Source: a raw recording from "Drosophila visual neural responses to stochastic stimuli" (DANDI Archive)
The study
The authors altered ion channel expression in single neuron types of the fly motion-detection circuit, to ask how the timing of inputs to the direction-selective T4 (light edges) and T5 (dark edges) cells relates to speed tuning. T4 receives excitation from Mi1 and Tm3 and inhibition from Mi4 and CT1.

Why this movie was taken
It is one of many recordings, from manipulated flies and genetic controls, made to compare T4/T5 responses; it was not chosen for what it shows. This living female overexpresses the potassium channel slowpoke in Tm3. T4 and T5 in the optic lobe carry GCaMP6f (brighter when calcium rises), imaged by two-photon at 930 nm. Left: fluorescence, fixed contrast. Right: dF/F against each pixel's 25th percentile in this clip, from -41.5% (black) to +375.7% (white), dim pixels damped. The clip covers 0 to 59.69 s (195 frames, 4 raw frames averaged each, 13 Hz stated), the start of a longer recording. The session used visual stimuli, but what was shown here, and when, is not stored. Horizontal stripes or uniform flicker are probably stray stimulus light. Frames appear already motion-corrected (black margins and jumps possible); bleaching is uncorrected. Scale unknown; view may be rotated or mirrored.

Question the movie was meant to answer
Does calcium signal in T4/T5 change during this minute, and if so where, when and how strongly?

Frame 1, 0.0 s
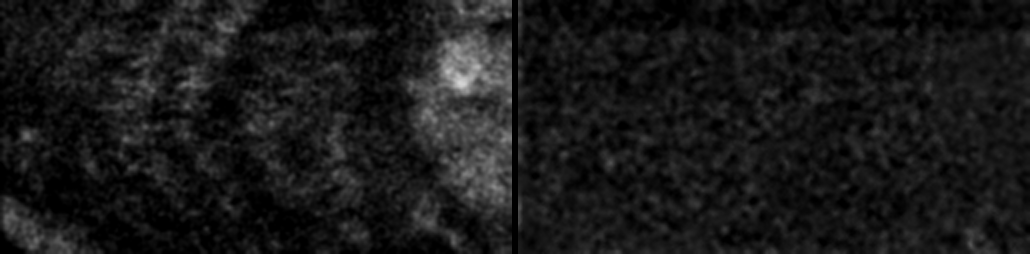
T4 and T5 are the fly's first direction-selective neurons. In other work, T4 dendrites in the inner medulla compare light-edge inputs from neighbouring points in visual space: fast excitation from Mi1 and Tm3, flanked by inhibition from Mi4 and CT1. T5 does the equivalent for dark edges in the lobula. Both send axons to the lobula plate, where four layers each represent one direction of motion. A moving edge in the preferred direction should therefore depolarize a subset of cells, admit calcium through voltage-gated channels and brighten GCaMP6f in particular layers and retinotopic patches.

Here Tm3 carries extra slowpoke, a calcium-activated potassium channel that probably hastens repolarization and so alters the timing of one T4 input. T5 does not rely on Tm3, but one indicator labels both types, and a single fly cannot show the manipulation's effect without controls.

At this moment the labelled cells sit near resting calcium: dF/F is low and grainy, with no patch or layer standing out. Resting fluorescence marks faint, curved bands, probably neuropil layers, beside a much brighter rounded mass. That mass is near its own baseline too, so its brightness more likely reflects dense indicator or packed processes or somata than a response.

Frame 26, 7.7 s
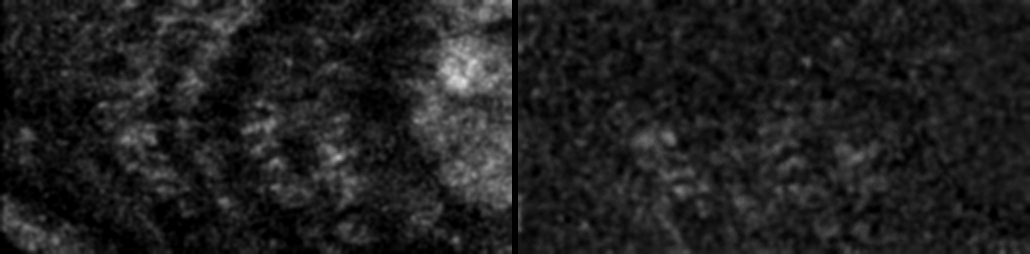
The T4/T5 population has moved from rest to its first clear calcium response. The neuropil stays near baseline through 6.5 s, then by 7.7 s clusters of small patches brighten along the outer curved band and in two parts of the neighbouring neuropil, the strongest by roughly 100% or more in dF/F. Calcium has probably entered through voltage-gated channels in depolarized cells, within about a second.

The response occupies only part of each band, leaving the rest near baseline, as expected if a retinotopic subset of columns is driven. Its appearance in several bands at once could reflect dendrites and axon terminals of the same cells, or T4 and T5 together; this view cannot separate them. A visual stimulus is the likely trigger, but its timing is unknown. The bright rounded mass stays flat, supporting the idea that its brightness is dense indicator rather than activity, and arguing against a whole-field light artefact.

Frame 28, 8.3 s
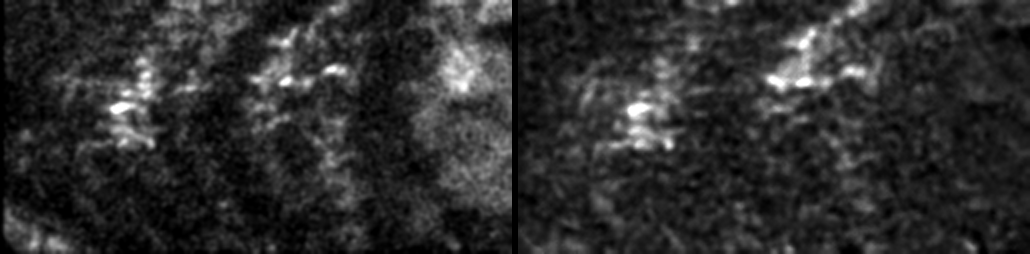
The calcium response in T4/T5 more than doubles and moves along the bands, so different cells are now active. In the outer band the active zone advances steadily from 7.7 to 8.3 s while its peak climbs from about 140% to roughly 350% dF/F, close to the top of the scale. In the neighbouring neuropil, the strands active at 7.7 to 8.0 s fade by 8.3 s, while others further along in the same direction become equally bright. The rounded mass shifts far less than the activity does, so tissue movement does not explain the advance; its brightest part rises by about a fifth, the rest stays flat.

A diffuse glow also starts to rise from 7.7 s, even between arbors, probably stray light from a brightening screen. A spreading light edge would drive mainly T4. Because these bands hold retinotopic maps, such an edge driving successive columns is the simplest guess; unrelated local stimuli could also produce this in so few frames. Fading within about 0.3 s fits brief calcium entry followed by extrusion and GCaMP6f's fast decay. The thin links between bright spots are probably neurites carrying calcium between arbors.

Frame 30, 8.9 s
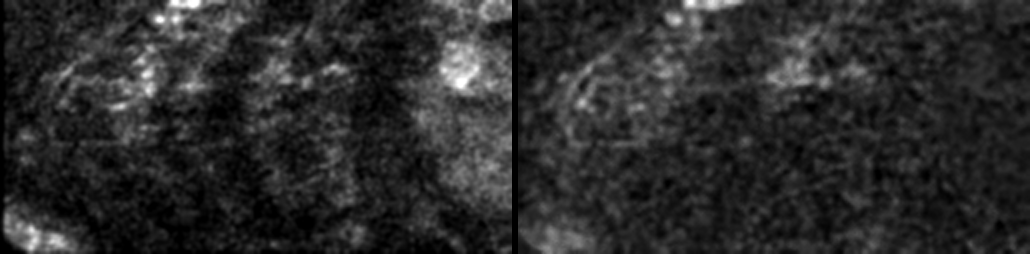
The active set of T4/T5 cells keeps moving along the outer band and is now leaving the imaged area, while the neighbouring neuropil recovers. By 8.6 s the outer band's strongest patches have dimmed sharply and beads of arbor further along have lit up. By 8.9 s those fade too, and the peak lies at the field's edge. This ordered advance strengthens the case for a moving stimulus driving successive columns over unrelated local responses.

In the neighbouring neuropil, activity does not advance further within view. The same patches stay bright through 8.6 s and fade in place by 8.9 s, either from slower calcium clearance or because their input lasted longer.

Thin curved fibres flanking the outer band roughly double in brightness by 8.6 s, just after its arbors peaked, probably neurites carrying the signal between arbors and axons or somata. A bright cluster beyond the neuropil rises by almost 90% at the same time; it may be cell bodies. The brightest part of the rounded mass gains about 30%, more than the stray light adds, while the rest of it stays flat. Such late, slower rises fit calcium reaching somata or large neurites, though a small focus change could contribute.

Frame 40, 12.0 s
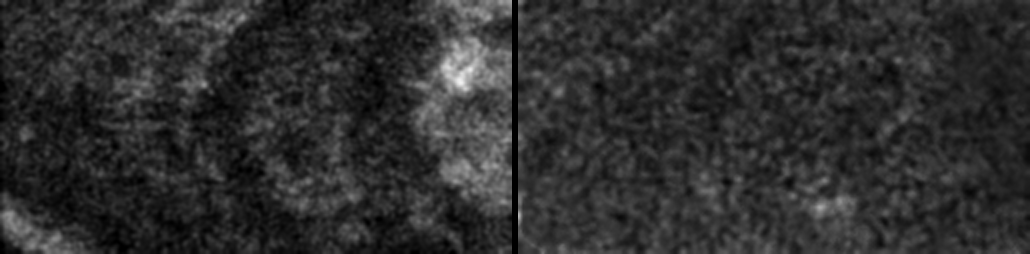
The driven T4/T5 cells return to rest, and a smaller calcium response then starts elsewhere in the map. By 9.5 s most of the outer band has recovered; its last bright arbors, at the field's edge, are gone by 9.8 s. One small spot in the neighbouring neuropil persists to 9.8 s, and by 10.8 s both regions are near baseline. This decay over about a second fits calcium extrusion and GCaMP6f unbinding once input ends, with no sign of sustained firing or a rebound response.

A cluster then appears towards the opposite end of the neighbouring neuropil, near the tissue's lower edge. It reaches about 140% dF/F at 11.4 s and about 200% at 11.7 s, and its centre moves away from that edge through 12.0 s, so neighbouring columns are being driven in turn. The diffuse glow is still climbing, so the screen is probably still brightening and a later position of the same light edge, or a second one, would explain the new site.

The tissue also shifted between 9.5 and 10.5 s. The possible cell-body cluster rose before that and stays roughly 40% raised at 11.4 s, so movement alone does not account for it.

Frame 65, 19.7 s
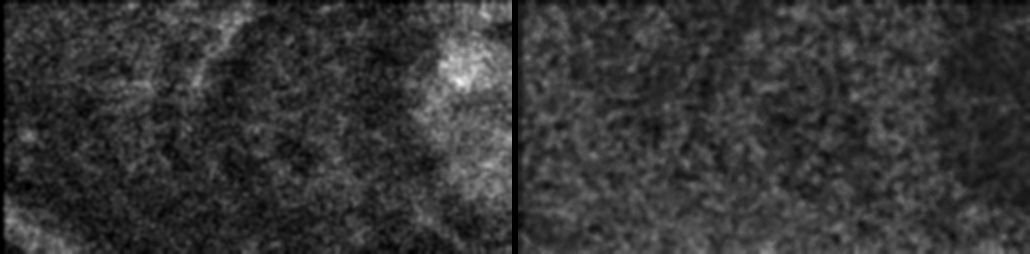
The T4/T5 response first runs on through the map, then the population rests for six seconds. The inner-neuropil activity seen at 12.0 s keeps advancing away from the tissue's lower edge: it is weaker and farther along by 12.3 s, and at 12.9 s a compact spot of about 140% dF/F stands on that neuropil's arc-facing margin. The end of the arc at the tissue's upper edge brightens from 12.9 s and reaches about 150% at 13.5 s. These successive sites probably reflect a moving edge passing over further columns. From 13.8 to 19.7 s no patch, layer or column stands out from the grain.

The rest coincides with a steady screen. The diffuse glow stops climbing at about 13.5 s and then holds, lifting dF/F by roughly 55% in dim tissue. The lift is similar in absolute size in the rounded mass and in the dark gaps, as expected of light added to the detector rather than of calcium or focus. T4 and T5 need moving contrast, so a bright but unchanging screen would leave them near rest. The added light also makes the neighbouring neuropil's resting outline look less distinct.

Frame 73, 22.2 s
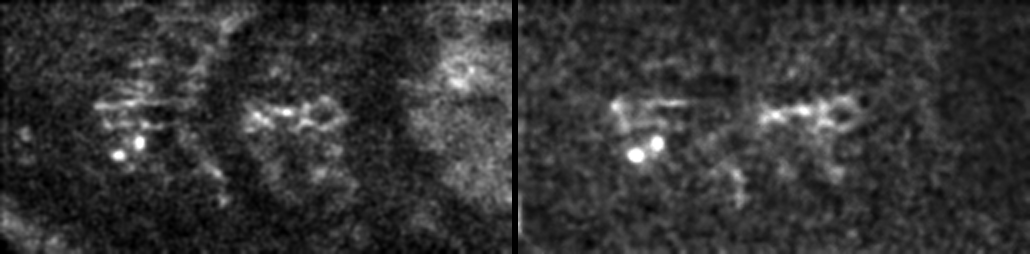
T4/T5 leave rest and build a new calcium response across several arbor regions, more slowly than at 7.7 s. They are still quiet at 20.6 s, although the arc-shaped band and its neighbours are already in sharper focus, so focus alone did not produce the response. By 20.9 s, faint strands brighten both in the neuropil between the arc and the rounded mass and on the arc's far side, and they strengthen together through 22.2 s, as connected arbors or columns driven by one stimulus would.

Between 21.2 and 21.8 s, two compact spots beside the far strands rise to near the top of the dF/F scale, perhaps axon terminals or neurites cut end-on. By 22.2 s, a stretch of the arc and weaker patches in the inner neuropil join. The first-active arbors stay bright, so cells are being added rather than replaced, probably by a slow or wide moving stimulus. The rounded mass stays flat.

The diffuse glow now falls, losing about a third by 22.2 s, so the screen is probably darkening, and a spreading dark edge would drive mainly T5. Both regions also responded while the glow was rising at 8.3 s. Neither therefore behaves like a purely T4 layer in the medulla or a purely T5 layer in the lobula; both may be lobula plate, where both types terminate, but this is a guess.

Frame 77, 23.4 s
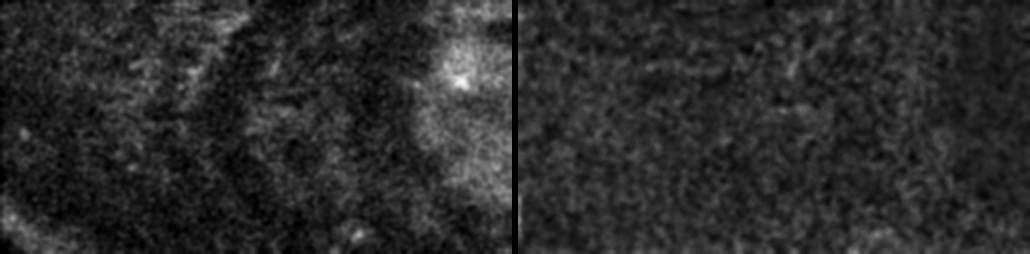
The driven T4/T5 cells reach their peak and then recover almost together, within about a second. At 22.5 s the strands on the arc's far side are still strengthening and the inner neuropil's main strand holds, while the stretch of arc that joined last is already fading. By 22.8 s both main sites have dimmed, including the two compact spots; only traces remain at 23.1 s, and by 23.4 s those arbors are near baseline.

The shared decline suggests that input to these cells ended at about the same time, followed by calcium extrusion and GCaMP6f unbinding. Activity fades in place rather than passing to neighbouring columns, which weakens my suggestion at 22.2 s of a slow or wide moving stimulus; one that stopped, reversed or disappeared would fit as well.

At 23.4 s a bright spot appears near the tissue's lower edge and the resting outlines differ slightly, so a focus shift may exaggerate the final drop.

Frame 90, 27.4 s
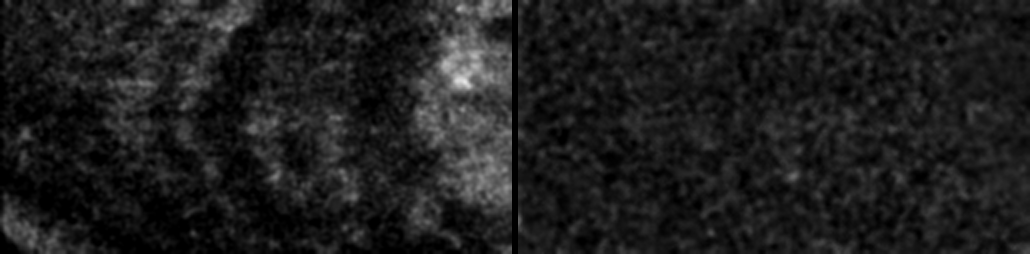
T4/T5 are mostly at rest, with two small, brief rises instead of another broad response. The first is in a thin process crossing the outer band. It brightens by 24.6 s, reaches about 140% dF/F by 25.2 s, and returns near baseline by 26.2 s. It is probably a neurite carrying calcium between arbors: its outline is visible at rest, it spans only part of the field, unlike a stripe of stray light, and the same stretch brightened at 8.6 s. Movement into focus could still explain some of the rise.

The second is a clearer calcium response. From 25.5 s curved strands brighten weakly in the inner neuropil, and at 25.8 s two adjacent spots in the outer band peak at about 200%, falling to about 150% at 26.2 s. They are the same two compact spots that peaked at 22.2 s, so one small set of terminals or neurites has been driven twice while the diffuse glow was falling. By 26.8 s almost all of this has gone. A second dark edge, or a later part of the same one, would explain the repeat.

By 27.4 s no arbor stands out, the glow has reached its floor, and the rounded mass has stayed flat. The spot near the tissue's lower edge vanishes after 24.0 s but returns at 25.5 s, so it may be a small response of its own rather than a focus shift.

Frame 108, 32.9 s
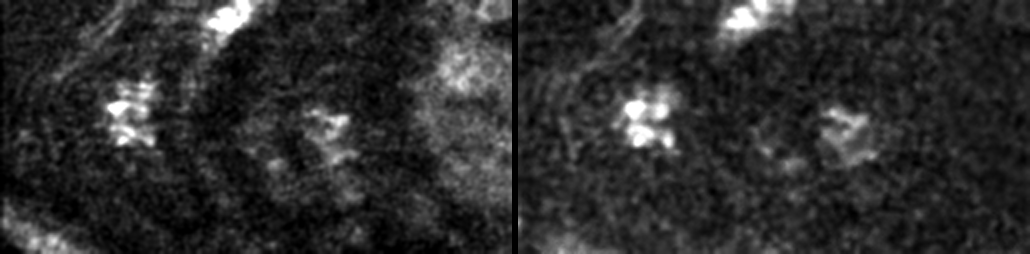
T4/T5 cells stay at rest for almost five seconds, then several arbor regions respond strongly in quick succession. No patch stands out from the grain through 32.0 s. At 32.3 s, spots on the arc's far side (about 200% dF/F) and in the inner neuropil (about 140%) rise first. The arc joins at the tissue's upper edge by 32.6 s. By 32.9 s a tight cluster of four spots on the far side and the arc patch are near the top of the scale, while a branched strand in the inner neuropil reaches about 250 to 300%, with fainter spots beside it.

The diffuse glow starts to climb again at 32.3 s, about 24.5 s after its first rise, and the far-side and inner arbors that open this response overlap those active at 8.0 s. A brightening stimulus has probably been repeated, driving matching columns of mainly T4 in these regions. The separated spots may be neighbouring terminals or dendritic tufts.

Thin fibres flanking the far-side neuropil and the possible cell-body cluster brighten too, the latter by about 50%, as at 8.6 to 8.9 s. This recurrence favours calcium reaching neurites and perhaps somata, although the rounded mass's slightly altered outline leaves a focus shift possible.

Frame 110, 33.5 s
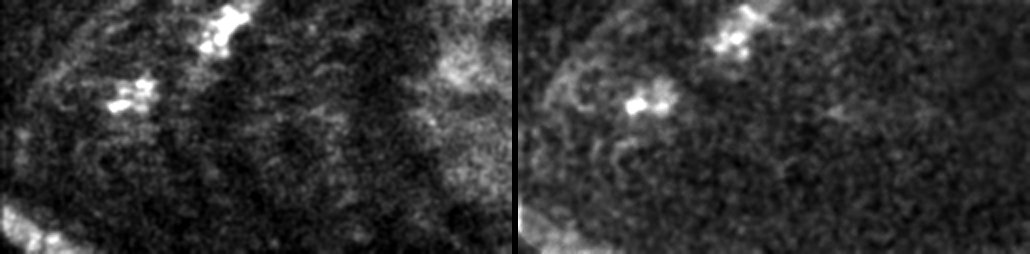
The T4/T5 response is already changing its membership: some columns are recovering while neighbouring ones join. In the far-side cluster, the lower pair of spots dims sharply by 33.2 s and is almost gone by 33.5 s. The upper pair stays bright, and strands just beyond it strengthen at 33.2 s. On the arc, calcium spreads the opposite way, from the tissue's upper edge into a row of beads farther along. The inner neuropil fades to near baseline.

These opposed shifts are not tissue movement, since the surviving spots barely move. If the two regions are different lobula plate layers, cells with opposite preferred directions, driven by edges moving in opposite directions, could explain them. Reversed maps are another possibility, but in other work the inner optic chiasm inverts the anteroposterior axis only between medulla and lobula, not between either of these and the lobula plate [PMC6797552].

The flanking fibres become more diffuse, with small ring-like outlines, possibly somata. The possible cell-body cluster at the tissue's lower edge has more than doubled in brightness without moving much, so calcium is probably reaching it; a small focus shift may contribute.

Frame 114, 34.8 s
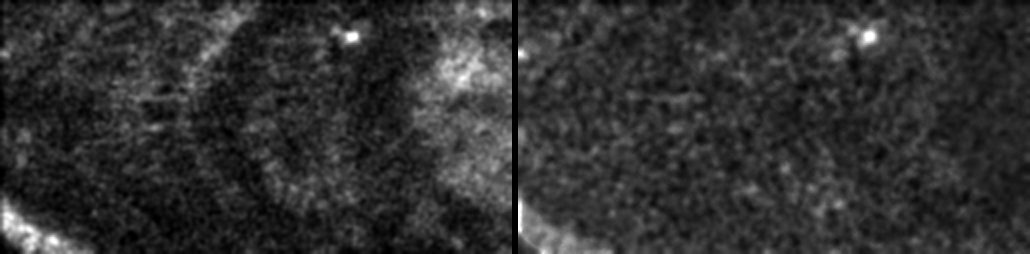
The T4/T5 cells active at 33.5 s recover, and an inner-neuropil response follows. By 33.8 s the far-side cluster has dimmed sharply and the arc's signal has weakened and spread farther along; both are near rest by 34.8 s, consistent with rapid calcium clearance once input ends.

As these arbors fade, thin processes stand out at 34.2 s, joining the arc to the curved fibres beyond the far-side neuropil. They persist at 34.5 s and are faint by 34.8 s. They are probably neurites in which calcium outlasts the arbor signal. Some bend into hooks, so the ring-like outlines at 33.5 s look more like curved neurites. The possible cell-body cluster at the tissue's lower edge peaks only now, at about 150% above rest around 34.2 to 34.5 s, over a second after the arbors. That delay fits calcium reaching somata or large neurites and clearing slowly there, although sharper focus may contribute.

In the inner neuropil, a strand brightens from 33.8 s and reaches about 250% dF/F at 34.2 s. A neighbouring spot nearer the tissue's upper edge then takes over and nears the top of the scale by 34.8 s as the strand fades. Input has probably passed to an adjacent column or arbor; a continuing edge or a separate stimulus would fit. Weaker spots also appear toward that neuropil's opposite end by 34.5 to 34.8 s.

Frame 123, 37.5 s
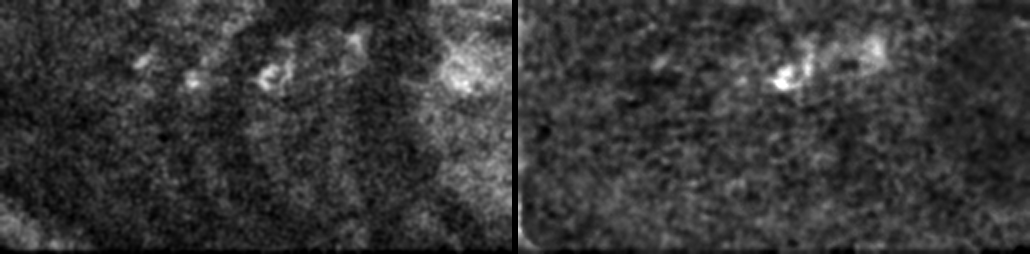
T4/T5 cells run two inner-neuropil responses at once, and one arbor is driven twice without fully recovering. The spot near the upper edge stays near the top of the dF/F scale to 35.4 s. At that neuropil's opposite end a cluster of nearly 300% stands out at 35.1 s and about 340% at 35.4 s, moving toward the tissue's lower edge, opposite to the advance along the same stretch at 11.4 to 12.9 s. It has halved by 35.7 s and is gone by 36.0 s. The two ends reverse direction independently, so more than one edge, or cells preferring different directions, is likely.

The upper spot falls to roughly half its peak by 36.3 s, then rises again from 36.6 s with a faint strand reaching toward the arc. The diffuse glow, level since about 34.5 s, resumes its climb just then, so renewed brightening of the screen probably re-drives the cell. By 36.9 s the strand's arc-side end is bright too, and by 37.5 s that end is a loop of spots near the top of the scale while the first spot dims. Calcium probably fills linked arbors whose inputs are staggered in time.

The arc brightens modestly at 36.9 s, and by 37.5 s compact spots on it and its far side roughly line up with the inner pair. This suggests matching positions in several layers, although slight movement at 37.5 s makes these weaker rises less certain.

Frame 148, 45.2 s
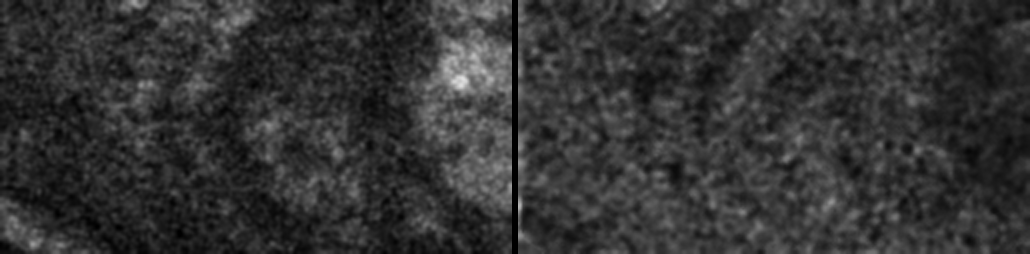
The T4/T5 cells active at 37.5 s recover completely, and the population then rests through 45.2 s. The inner neuropil's arc-side loop stays bright through 38.2 s, drops steeply by 38.5 s and is back in the grain by 38.8 s, so calcium cleared within about half a second once the signal began to fall. No rebound or lingering signal follows, which suggests that input to these columns stopped cleanly.

This is another long quiet spell, like those before 20.6 s and 32.0 s, with no arbor response between 38.8 and 45.2 s. The diffuse glow reached its upper level by about 37.2 s and holds there until it starts to dip at around 44 s. As at 13.8 to 19.7 s, the cells rest while the screen is probably bright and unchanging, which fits neurons that need moving contrast.

A faint line along the arc's margin at 42.8 s, and again at 45.2 s, is paired with a darker strip beside it. That pairing fits a small tissue shift better than calcium entry. The inner neuropil's outline is also clearer at 45.2 s without a matching local dF/F rise, so it probably reflects resting indicator in changed focus.

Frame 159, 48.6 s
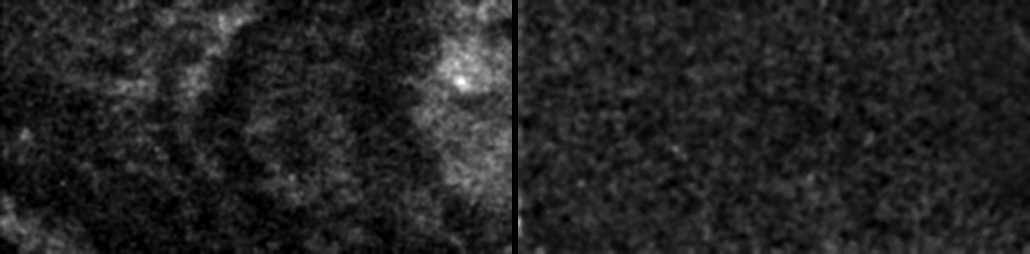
A brief inner-neuropil response interrupts the quiet spell, after which T4/T5 rest through 48.6 s. At 45.5 s, strands along that neuropil's arc-facing side and a loop farther toward its lower end rise together from rest to about 300% dF/F; raw fluorescence brightens at the same sites. By 45.8 s only a trace of about 100% is left. Several arbors were probably driven at once by a short input and cleared their calcium within a few tenths of a second. The outer bands barely respond. Because the event fills a single 0.3 s sample, a brief movement cannot be fully excluded, but the local rise in raw fluorescence favours calcium.

One small spot in the inner neuropil at 46.8 s, very roughly 150% and absent at 46.5 and 47.4 s, is doubtful: a briefly driven terminal, noise or slight movement would all fit. A patch at the tissue's lower edge at 47.4 s is equally brief.

The diffuse glow falls almost everywhere from about 45 s, most steeply between 45.8 and 46.5 s, including in dim tissue between arbors, so the screen is probably darkening again, as it was at 21 to 26 s. A response at this time would belong mainly to T5, driven by a dark edge.

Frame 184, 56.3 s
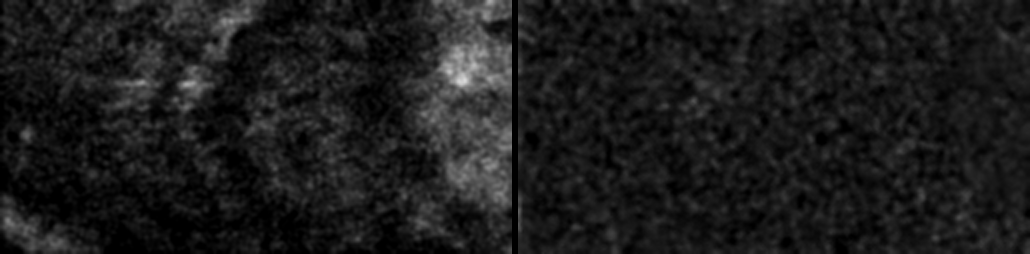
A few T4/T5 arbors in the inner neuropil produce one local calcium response, then the population rests again. The inner neuropil is at baseline at 48.6 s. From 48.9 s spots on its arc-facing margin and a patch near the tissue's lower edge brighten, and by 49.2 s a short stack of spots nears the top of the dF/F scale, at about 340%, with a haze of strands beside it. The peak holds to 49.5 s, is still about 270% at 50.2 s and is gone by 51.1 s. This slow decline suggests input that lasted longer than at 45.5 s, or a larger calcium load.

The spots are probably neighbouring terminals or dendritic tufts of one or a few driven columns. A weak spot in the outer band rises at 49.8 s, where the two compact spots lay at 22.2 and 25.8 s. The inner margin also responded weakly at 26.2 s, likewise while the diffuse glow was falling. That recurrence, about 24 s later, favours a repeated darkening stimulus acting mainly on T5 over spontaneous activity.

The glow reaches its floor at about 50.8 s. From 51.1 to 56.3 s no arbor responds, as expected if the screen is dark and unchanging. The rounded mass stays flat.

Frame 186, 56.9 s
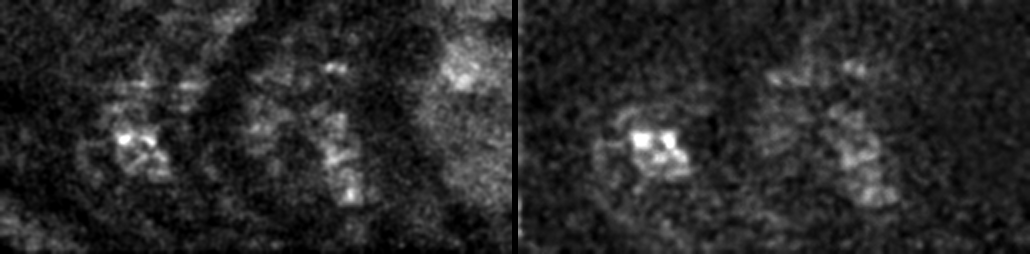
T4/T5 launch one of this clip's broadest calcium responses, from rest to several arbor regions in about 0.3 s. All is quiet at 56.3 s. By 56.6 s a cluster on the arc's far side nears the top of the dF/F scale, with a weaker strand in the inner neuropil and a small spot on the arc. These sites start together, so one stimulus probably depolarized matching columns, though their order is unresolved.

By 56.9 s the far-side peak has passed to two adjacent arbors while the first ones stay moderately raised. Resting landmarks keep their place, so this is recruitment rather than movement. The inner strand lengthens, and a parallel, fainter patch nearer the arc joins with spots toward the upper edge. Two parallel strands could be separate lobula-plate layers or different depths of one neuropil. The arc spot has already faded, so columns differ in timing. Faint curved neurites beside the far-side cluster brighten too; the rounded mass stays flat.

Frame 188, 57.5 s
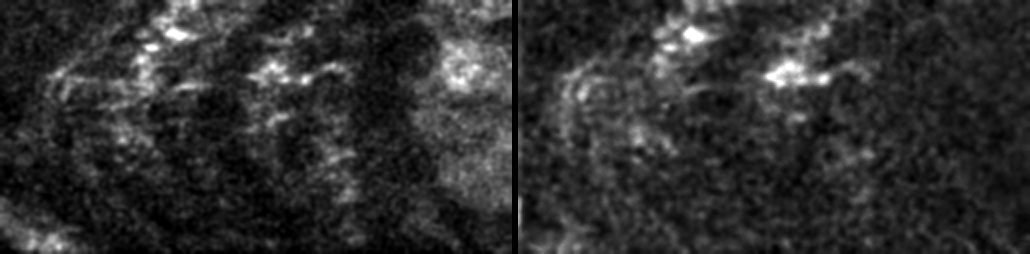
The driven set of T4/T5 cells keeps moving through the map, with earlier columns recovering as others join. By 57.2 s the far-side cluster that peaked at 56.9 s has dimmed sharply, and calcium rises along a chain of beads toward the tissue's upper edge, where the strongest patch nears the top of the dF/F scale by 57.5 s.

The inner neuropil follows the same direction: its long strand fades while a beaded line closer to the upper edge, linking the two parallel strands, brightens strongly and then concentrates at its arc-side end. This shared, stepwise advance resembles that at 8.3 s and probably reflects one moving stimulus crossing aligned maps. The linking line may be neurites connecting neighbouring layers.

Curved fibres flanking the outer cluster brighten by 57.5 s as its arbors fade, perhaps neurites with slower calcium, but finer outlines and brighter lower-edge tissue suggest a focus shift contributes. The rounded mass shows no comparable response.

